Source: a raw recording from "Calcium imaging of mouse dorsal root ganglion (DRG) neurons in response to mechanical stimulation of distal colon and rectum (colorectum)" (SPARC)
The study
The authors remove the colorectum with its spinal nerves and T12 to S1 DRGs, keep them in 32–34°C Krebs solution, and image one ganglion at a time while stimulating the colorectum mechanically, then chemically, to characterise colorectal afferents and locate them among the DRGs.

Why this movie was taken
It is one of many recordings, by animal, ganglion and stimulus, not chosen for what it shows. It films the L2 DRG of a male, 20.7 weeks, zymosan group. VGLUT2 sensory neurons express the calcium sensor GCaMP6f (brighter when calcium rises); only a small share serve the colon. The stimulus, read from the file name, is probably graded distension (15 to 60 mmHg); onset times are not recorded. Widefield. Top: fluorescence as deposited, reduced in size. Bottom: same field, aligned, each spot's rise over baseline relative to its surroundings (black none, white 5%), lightly smoothed; it hides field-wide changes, and focus shifts, movement or debris can light it up. Rings or crescents there are probably dust. 175 frames, 0 to 34.8 s, one in 12 of 2100 kept, so brief events can be missed. Scale not recorded.

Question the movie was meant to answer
Do any neurons in this ganglion change their calcium signal during the recording, and if so which, when and how?

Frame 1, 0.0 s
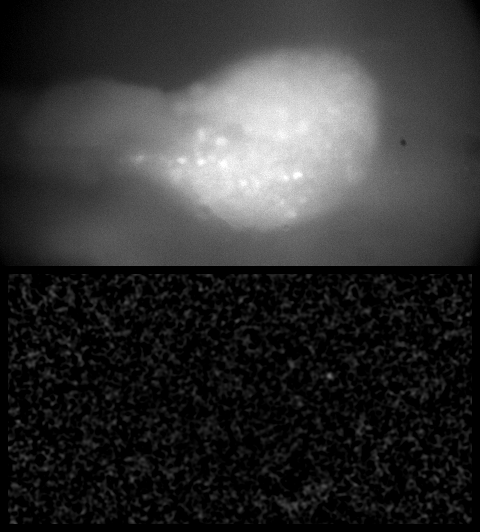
This L2 ganglion holds the cell bodies of pseudounipolar sensory neurons, each with one branch running to the periphery and another toward the spinal cord. When a colorectal ending is stretched, mechanically gated channels depolarise it. Spikes travel up the nerve and also invade the soma, where voltage-gated channels admit calcium, so GCaMP6f in VGLUT2 neurons should brighten within a fraction of a second and fade more slowly. Distension is probably about to test which of these somata serve the colon and at what pressure they are recruited. L2 supplies mainly skin and muscle, so few responders are expected. Zymosan may have sensitised some endings, but one recording cannot show that.

At the start the ganglion is mostly quiet. Its swollen body glows diffusely, blending many out-of-focus somata with tissue autofluorescence, and tapers into a dimmer nerve or root. A scatter of brighter somata lies mainly near that taper and along one flank; they may express more sensor, sit closer to the surface, or hold high resting calcium, perhaps through damage, so brightness alone does not mean firing. The rise map shows only one faint, soma-sized spot, in the half of the ganglion away from the taper. That neuron may carry slightly raised calcium already, but one frame cannot separate this from noise.

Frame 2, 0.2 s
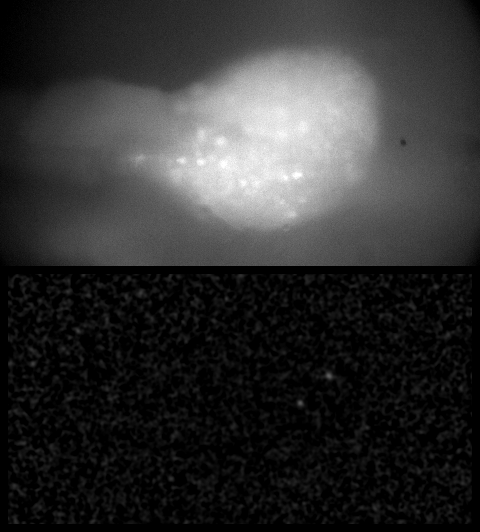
Two neurons now appear to carry slightly raised calcium while the rest of the ganglion stays quiet. The soma flagged in the first frame is still above its surroundings 0.2 s later in the same place, which makes random noise a less likely explanation. A second soma-sized spot, nearer the ganglion's centre, has become distinct where there was at most a faint hint before. Both rises are only about 1 to 2%, and neither cell stands out in the raw fluorescence.

A rise within 0.2 s fits calcium entering through voltage-gated channels after one or a few spikes. The steadier first neuron could be firing slowly, or clearing calcium from activity before the recording began. With stimulus onset unknown and the rest silent, this may be ongoing discharge rather than a response to distension. The bright somata near the taper and along the flank show no rise, supporting the view that their brightness is not firing.

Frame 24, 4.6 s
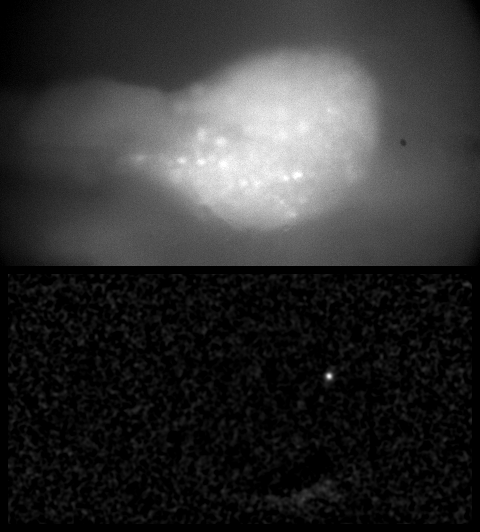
One neuron has begun a clear calcium response while most of the ganglion stays quiet. The soma flagged at the start first let its calcium slip, losing about a third of its small rise by 1.4 to 1.8 s without reaching background. It then rose from about 2.2 s, climbed steeply to 3.2 s and has stayed high to 4.6 s, at roughly 5 to 6% over its surroundings. It now stands out in the raw fluorescence too.

A climb over about a second followed by a plateau suggests repeated spiking, with calcium entry keeping pace with clearance; a single spike's signal should have begun to fade. This could be a slowly adapting colorectal afferent recruited by distension, but without a stimulus time, spontaneous bursting remains possible.

The more central neuron held about 2% until roughly 3.4 s and has lost about half of that by 4.6 s. A rise held for three seconds probably needed continued sparse spikes, and the fall suggests they have stopped. The diffuse patch flickering along the ganglion's edge is probably movement.

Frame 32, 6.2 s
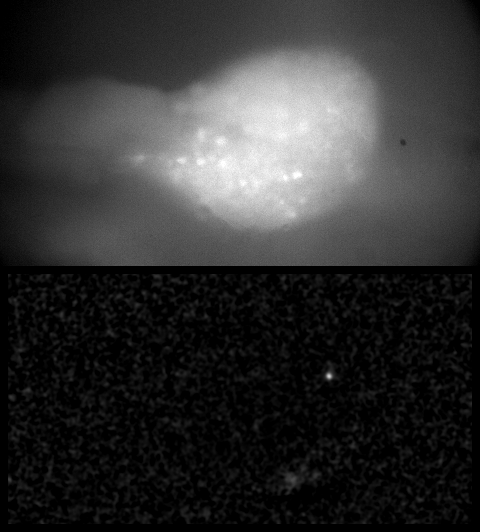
The responding neuron still holds raised calcium but is now slowly losing it. Its signal stays near its peak until about 4.8 s, then slips gradually to perhaps three-quarters of that by 6.2 s, and the soma is harder to pick out in the raw fluorescence. The fall is much slower than the climb, so the cell is probably still firing at a lower rate, as a slowly adapting stretch afferent would under a held distension. Slow clearance by pumps and mitochondria after firing has stopped could look similar, because DRG somata often take seconds to recover.

No second neuron joins it. The more central cell is now lost in background, consistent with a brief, weak episode that has ended.

The diffuse patch at the ganglion's edge fades by 5.6 s and reappears slightly farther inward, which supports tissue movement rather than calcium. That movement could also account for a little of the responder's dimming.

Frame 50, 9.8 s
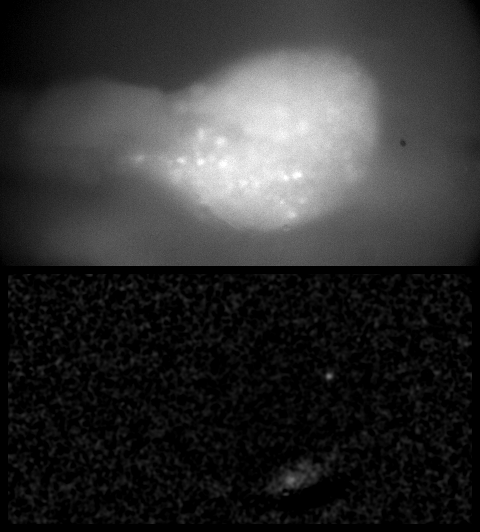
The responding neuron keeps losing calcium, so its strong firing has ended or slowed. Its GCaMP6f signal slides without any renewed climb to about 60% of its 6.2 s level by 9.8 s, which is half of its peak, and the soma now merges with its neighbours in the raw fluorescence. The decline lasts several seconds, whereas GCaMP6f in intact DRG somata can resolve single spikes at up to about 4 Hz (PMC6513768). The sensor is therefore not what makes it slow. Calcium is probably either still entering with sparse, adapting spikes or being cleared slowly by pumps and mitochondria; the movie cannot separate these.

The soma dims by about a quarter between 8.2 and 9.0 s, while the edge is nearly still, so movement is unlikely to explain most of the fall. The edge patch comes and goes earlier, returns at about 9.0 s and is strong at 9.8 s, now bordered by a dark band, as expected if the ganglion's edge shifts, perhaps tugged through its nerve.

A second neuron, near the middle of the ganglion toward the flank, probably makes a very small transient. Its soma reaches only 1 to 1.5% at about 6.6 to 7.2 s, while the edge is calm, and fades over the next second or two, as one or a few spikes would produce.

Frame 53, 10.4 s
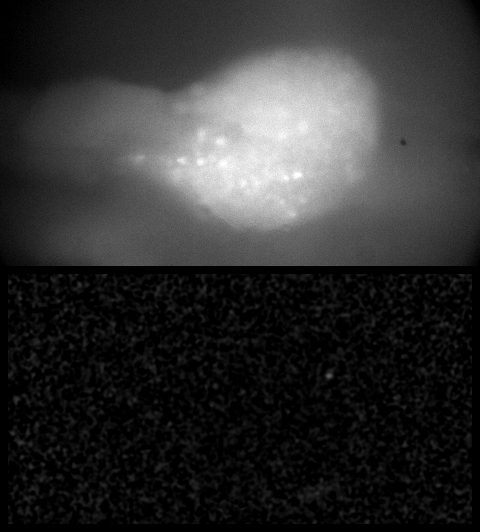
The ganglion's edge relaxes back toward its baseline position or focus while the one responding neuron keeps slowly losing calcium. The edge patch and its dark border hold until 10.0 s, then fade together and are almost gone by 10.4 s. The small somata on that flank also look softer in the raw fluorescence, so tissue and focus moved there rather than a group of neurons clearing calcium together. Colon contraction pulling on the nerve or bath flow could cause such a shift, but the movie shows neither.

The responder stays in place and dims only slightly, to perhaps 1.5 to 2%, with no step matching the edge's return. That strengthens the case that its signal is real calcium. A residue this long after the 3 to 5 s peak fits slow clearance or sparse remaining spikes. No other neuron rises above the noise.

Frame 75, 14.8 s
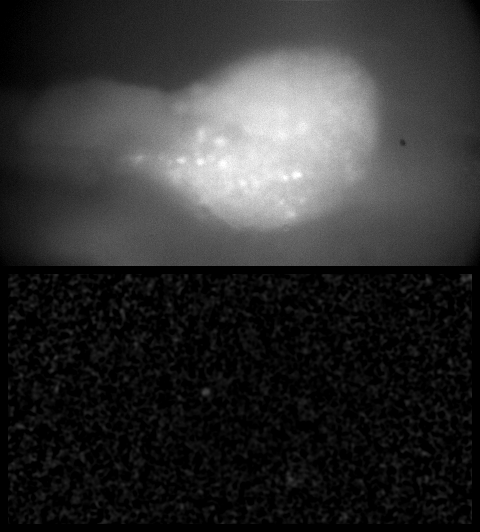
A second clear responder, a neuron at the base of the taper, fires briefly while the first is still clearing its calcium. Its soma is at noise at 10.4 s, jumps to about 4% by 10.8 s, falls by half by about 11.6 s and is lost by about 13.6 s. A rise within 0.4 s and a decay constant near 1.2 s fit calcium entry from a few spikes, unlike the first neuron's sustained episode. The ganglion's edge is shifted for much of 10.6 to 11.8 s, but this soma fades while that shift persists, so movement is a poor explanation.

A third neuron, next to the brightest flank soma, makes an even briefer transient: it rises at 12.2 s to 2 to 3% and is gone by about 13.2 s, as one or a few spikes would produce. The edge is relaxing then, but the rise is compact, and the bright soma beside it does not change.

The first responder still holds about 1.5% at 12.6 s and reaches noise only at about 14.4 s, a recovery of nearly ten seconds. From 14.0 s a soma within the bright cluster beside the taper begins to rise, reaching nearly 3% at 14.8 s. Distension may be recruiting different afferents, but scattered spontaneous spikes would look the same without a stimulus time.

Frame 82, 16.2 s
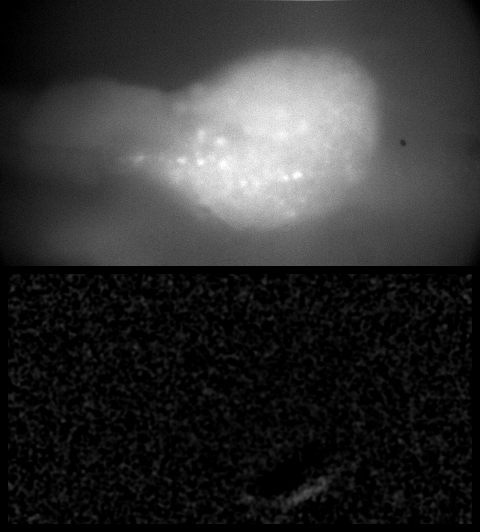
The soma in the cluster beside the taper is finishing a short calcium transient. Its GCaMP6f signal stays at about 2 to 3% from 14.8 to 15.6 s, halves by 16.0 s and is down to a trace of about 1% by 16.2 s. It had risen in two steps, a shoulder of about 1% from 14.0 s and then a jump at 14.8 s, which suggests a few spikes rather than one. Clearance with a decay constant near a second resembles the brief event at the base of the taper and differs from the first responder's sustained episode. It fades in place while the flank is nearly still at 15.6 to 15.8 s, so movement is an unlikely cause.

The flank then shifts abruptly at 16.0 s and holds at 16.2 s. A dark band inside a bright rim, with the small somata there softening together, indicates displacement or defocus, not a group of neurons firing. Colon movement pulling on the nerve could cause it, but no soma clearly responds with it. Whether the brief transient was evoked or spontaneous remains unresolved.

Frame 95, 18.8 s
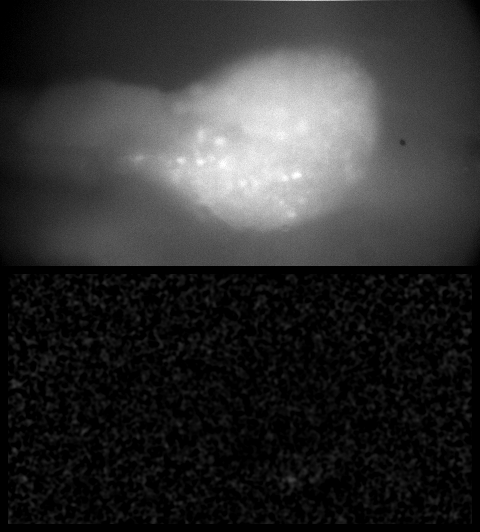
The ganglion's neurons stay quiet while its flank keeps being moved. The displaced edge holds to 16.6 s, is back near baseline at 17.0 s, shifts again more strongly by 17.6 s, then relaxes through 18.4 s and is nearly settled at 18.8 s. The dark band and bright rim appear and vanish together each time, and the small flank somata look sharper again once it settles, so this is tissue moving, not calcium entering a group of cells. Repeated tugging through the nerve by a contracting colon, or bath flow, could drive it.

Neither the first responder nor the two briefly active somata near the taper rise again, so these shifts do not by themselves trigger detectable firing in them. A faint spot remains at 18.8 s over a small bright flank soma; in that place, just as the edge settles, refocusing is more likely than a spike, and one frame cannot decide.

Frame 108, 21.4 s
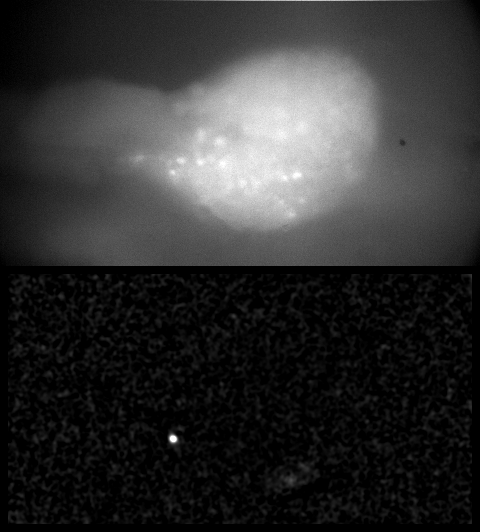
The neuron at the base of the taper, which fired briefly at about 10.6 to 11 s, begins the strongest calcium response so far. Its soma is at noise through 19.6 s and rises in two stages. It first jumps to about 5% by 20.2 s, close to the size of its earlier transient, and sags to under 4% by 20.6 to 20.8 s. It then climbs steeply to about 12% by 21.4 s, far above the map's 5% ceiling, and stands out clearly in the raw fluorescence. This suggests a short burst like the first, followed by a denser train of spikes that adds calcium faster than pumps and buffers remove it.

The flank begins shifting again at about 20.0 s, but its diffuse patch eases slightly by 21.4 s while this compact soma still brightens, so movement is a poor explanation. Colon distension or contraction could drive both firing and tugging, yet earlier, stronger shifts came without such a response. One afferent firing weakly and then strongly would suit a stimulus that grows in steps, but the first responder stays silent this time, and spontaneous bursting remains possible.

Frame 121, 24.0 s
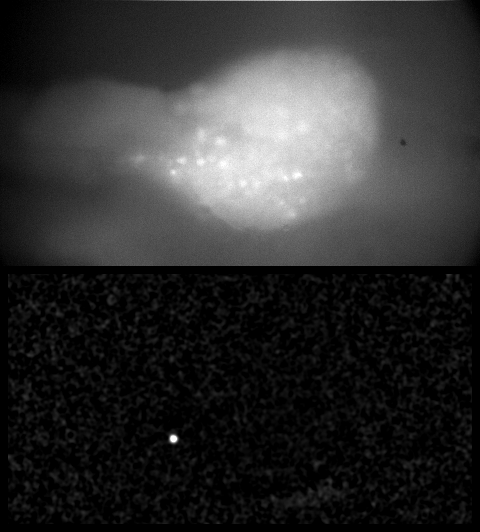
The neuron at the base of the taper keeps its calcium high, so its response is now a sustained episode rather than a brief burst. Its soma peaks at about 14% near 21.8 s and then holds a nearly flat 13% to 24.0 s, well above the map's 5% ceiling and distinct in the raw fluorescence. This same cell lost half of its earlier brief transient within about 0.8 s, so a level held for more than two seconds points to continued firing, with calcium entry balancing clearance. This would suit a slowly adapting afferent under held distension. Slower clearance of a larger calcium load could contribute, but would not alone keep the level flat.

The flank settles by about 22.0 s, shifts again at 22.8 to 23.2 s and is nearly still by 23.6 s, while this soma holds its signal throughout. That rules out flank movement as the source. No other neuron clearly joins, including the first responder, so any stimulus present is detectably exciting only this one cell here.

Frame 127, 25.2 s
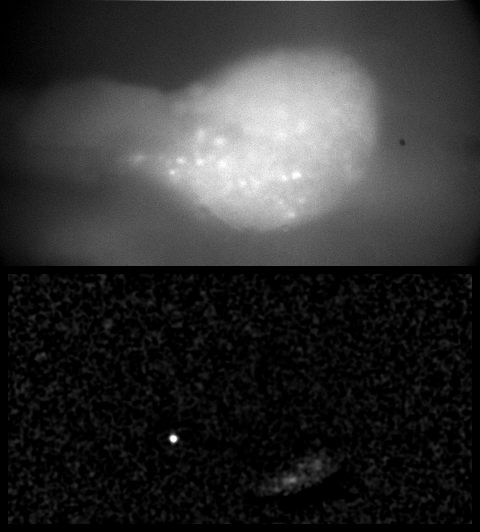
The neuron at the base of the taper keeps its calcium high, about four seconds after its steep climb. Its soma stays near or above the map's 5% ceiling through 25.2 s, though it looks slightly smaller there and less bright in the raw fluorescence than at 24.0 s. Calcium may therefore be starting to sag, as it would if firing were adapting and pumps and mitochondria were gaining on entry. The ceiling and a small focus change leave that uncertain.

The flank eases by 24.4 to 24.6 s, stirs at 24.8 s, then shifts abruptly at 25.2 s, with the dark band returning outside its bright patch. That is tissue movement, and the active soma does not follow it. A faint, soma-sized spot just inside the flank persists from 24.2 to 25.0 s, even when the edge is calmer. It could be a weak calcium rise, but at about 1% and beside moving tissue it cannot be counted as a responder.

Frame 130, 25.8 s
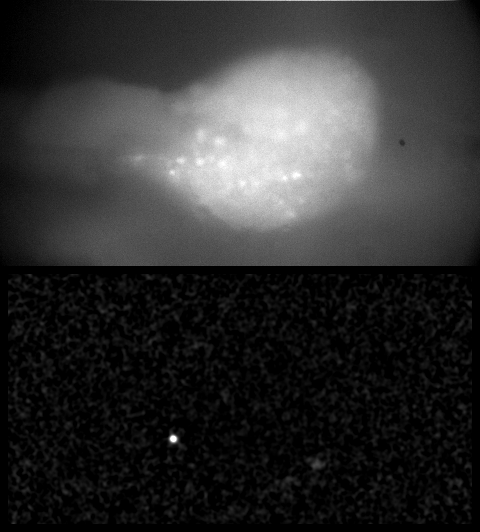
The neuron at the base of the taper still holds high calcium, now more than four seconds after its steep climb, but it is slowly losing some. Its soma remains compact and far above the map's 5% ceiling, so the map looks unchanged. In the raw fluorescence its rise over its surroundings has eased from about 13% at 24.0 s to about 11.5% at 25.6 to 25.8 s. The sag suggested at 25.2 s is therefore supported, and bright somata near the taper keep their contrast, so defocus is an unlikely cause. Firing probably continues at a falling rate, as an adapting afferent would under a held stimulus; some of the level could also be a large calcium load clearing slowly.

The flank meanwhile relaxes: its bright patch and dark border hold through 25.4 s, weaken at 25.6 s and are nearly gone by 25.8 s, with no matching change in the active soma. A faint spot of about 1 to 1.5% lingers just inside the flank, where one was seen before this shift. Its persistence slightly favours a weak calcium rise in one cell, but residual displacement or defocus could leave the same trace. No other neuron joins in.

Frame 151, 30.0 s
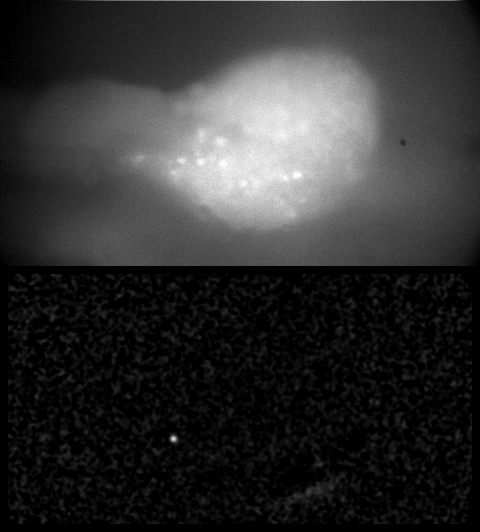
The neuron at the base of the taper begins to lose calcium quickly after a plateau of roughly seven seconds. Its level had already drifted to about 11%, dipped to 9 to 10% at 27.0 to 27.4 s and recovered to 11.5% by 28.2 s. From about 28.8 s it falls steeply, drops below the map's 5% ceiling and is near half its late-plateau level by 30.0 s, fading in the raw fluorescence too. The dip and recovery suggest that its firing slackened and picked up again, so spikes were still sustaining the plateau. Firing has now probably slowed sharply or stopped, letting pumps and mitochondria outpace entry. Afferent adaptation, a release of distension or the end of a spontaneous burst would all fit.

The flank shifts strongly at 26.4 s, eases by 28.0 to 28.6 s and moves again from 29.2 s. Bright somata near the taper keep their contrast to within about 1% through the dip and the fall, so defocus explains little of either. The faint spot inside the flank merges into the moving patch, which now favours displacement over a weak calcium rise. No other neuron joins in.

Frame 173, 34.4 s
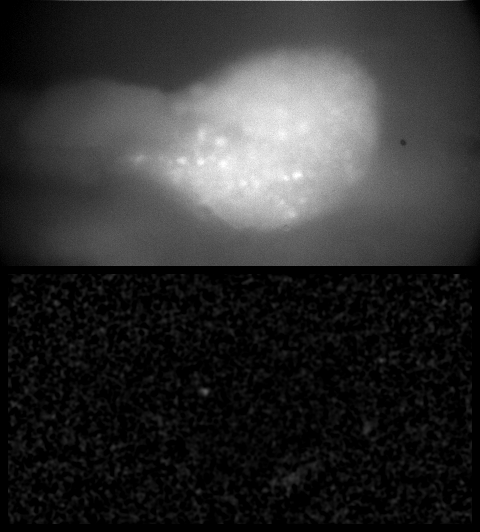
The neuron at the base of the taper finishes clearing its calcium, ending an episode of about 14 s. Its GCaMP6f signal falls smoothly from about 6% at 30.0 s to 3% at 31.4 s and 2% at 32.2 s, lingers as a trace of about 1% to 33.6 s and is close to noise by 34.4 s. The decay constant of about 2 s suggests that strong firing has stopped and that pumps and mitochondria are removing the load. The fall runs on through both shifts and calm of the flank, so defocus is not an important cause.

This fall is quicker than the first responder's, whose decay constant was nearly 5 s despite a smaller peak. It is slower than this same cell's recovery from its brief transient, at about 1.2 s, as expected if clearance slows after a larger load. The first cell may have kept spiking sparsely as it declined, although the two somata could simply clear calcium at different rates.

From about 33.8 s the soma in the cluster beside the taper that fired at 14 to 16 s rises again, reaching 2 to 3% by 34.2 to 34.4 s. Renewed flank movement overlaps, but a repeat in the same cell at the same size favours a second brief discharge.

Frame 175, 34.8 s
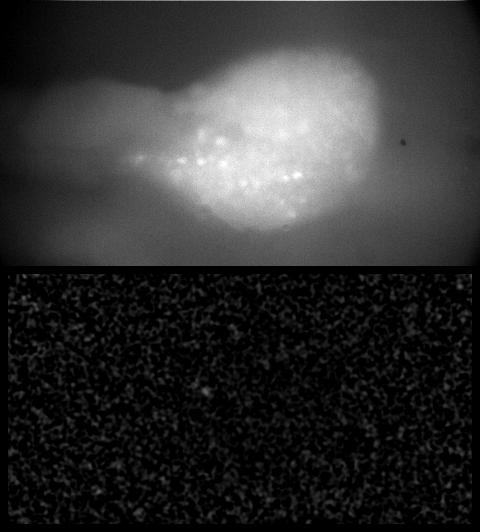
The soma in the cluster beside the taper keeps its small calcium rise to the last frame, so its second discharge is probably real. It stays at about 2.5 to 3% through 34.8 s without a clear fall, in the same place as its transient at 14 to 16 s. Meanwhile the flank patch fades and is gone by 34.8 s, so flank movement is a poor explanation. A few spikes would suffice, but the recording ends before the signal clears.

Over the whole movie, two neurons show sustained calcium episodes, the first peaking at about 3 to 5 s and the one at the base of the taper high from about 21 to 29 s. The second had already fired briefly at about 11 s, and the cluster neuron fires twice, about 19 s apart. Three others show only weak rises, and nearly all the brightest somata stay unchanged. This sparse, staggered activity fits colorectal afferents with different thresholds, but repeated firing at uneven strength also suits spontaneous discharge, and stimulus times would be needed to decide.

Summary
DRG somata report spikes arriving from their peripheral endings: voltage-gated channels admit calcium, GCaMP6f brightens, and pumps and mitochondria then clear the load. In this L2 ganglion that happened in only about six cells, mostly at different times. One neuron, in the half away from the taper, began slightly raised, climbed from 2.2 s, peaked at 5–6% at about 3–5 s and recovered by about 14.4 s. A more central cell held about 2% from 0.2 to 3.4 s and was gone by about 5.5 s. The neuron at the taper's base fired twice: a brief 4% transient at 10.6–13.6 s, then the strongest response. That began at 20.0 s in two steps, reached 14% near 21.8 s, sagged slowly, fell from 28.8 s and had nearly cleared by 34 s. A soma in the cluster beside the taper also fired twice, weakly, at 14–17 s and from 33.8 s to the end. Two others made single small transients, at about 7 s near the middle and at 12.2 s beside the brightest flank soma. The long episodes probably reflect spike trains, the small ones a few spikes. The ganglion's flank shifted repeatedly without detectably driving them.

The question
Yes: two neurons clearly change their calcium signal, and about four others do so weakly. The movie answers which, when and how clearly for the two, partly for the rest. The first is still raised at 9.8 s and absent at 18.8 s. The second, at the taper's base, has already fired once at 10.8 s, is intense at 25.2 s, also in the raw fluorescence, and is gone by 34.8 s. The weak rise at 34.8 s is probably real but incomplete; the one at 7 s is the least certain. Flank patches at 9.8 and 25.2 s are movement. The movie cannot show that distension caused any response, and sampling may have missed brief ones.

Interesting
1. The two main responders may be different kinds of afferent. In the shear recording of this same field the base-of-taper neuron fires strongly again, while the first responder stays silent; in a second distension recording, focused elsewhere, a blurred soma at the first responder's place fires. The first may be stretch-selective and the other sensitive to both stimuli, a pattern reported for pelvic rather than splanchnic afferents (PMC6288476). One recording each, without onset times, cannot exclude spontaneous firing. Repeat pressure-logged distension and shear with unstimulated controls.

2. Resting brightness does not predict activity. The strongest responder is only moderately bright at rest, whereas nearly all the brightest somata never rise here. Silence need not mean damage: in the shear recording, a fairly bright soma that is silent here responds strongly. Brightness may instead mark sensor level or depth. High potassium would test whether the other bright cells can respond; a viability dye and ATF3 staining would test injury.

3. The larger signal disappears faster: its decay constant is about 2 s, against nearly 5 s for the first cell. The first may have kept spiking sparsely, or may clear calcium more slowly. The base cell itself took only about 1.2 s after its brief transient, so load matters too. The difference is measured, its cause is not. Record spikes alongside, and compare recovery after matched nerve stimulation.

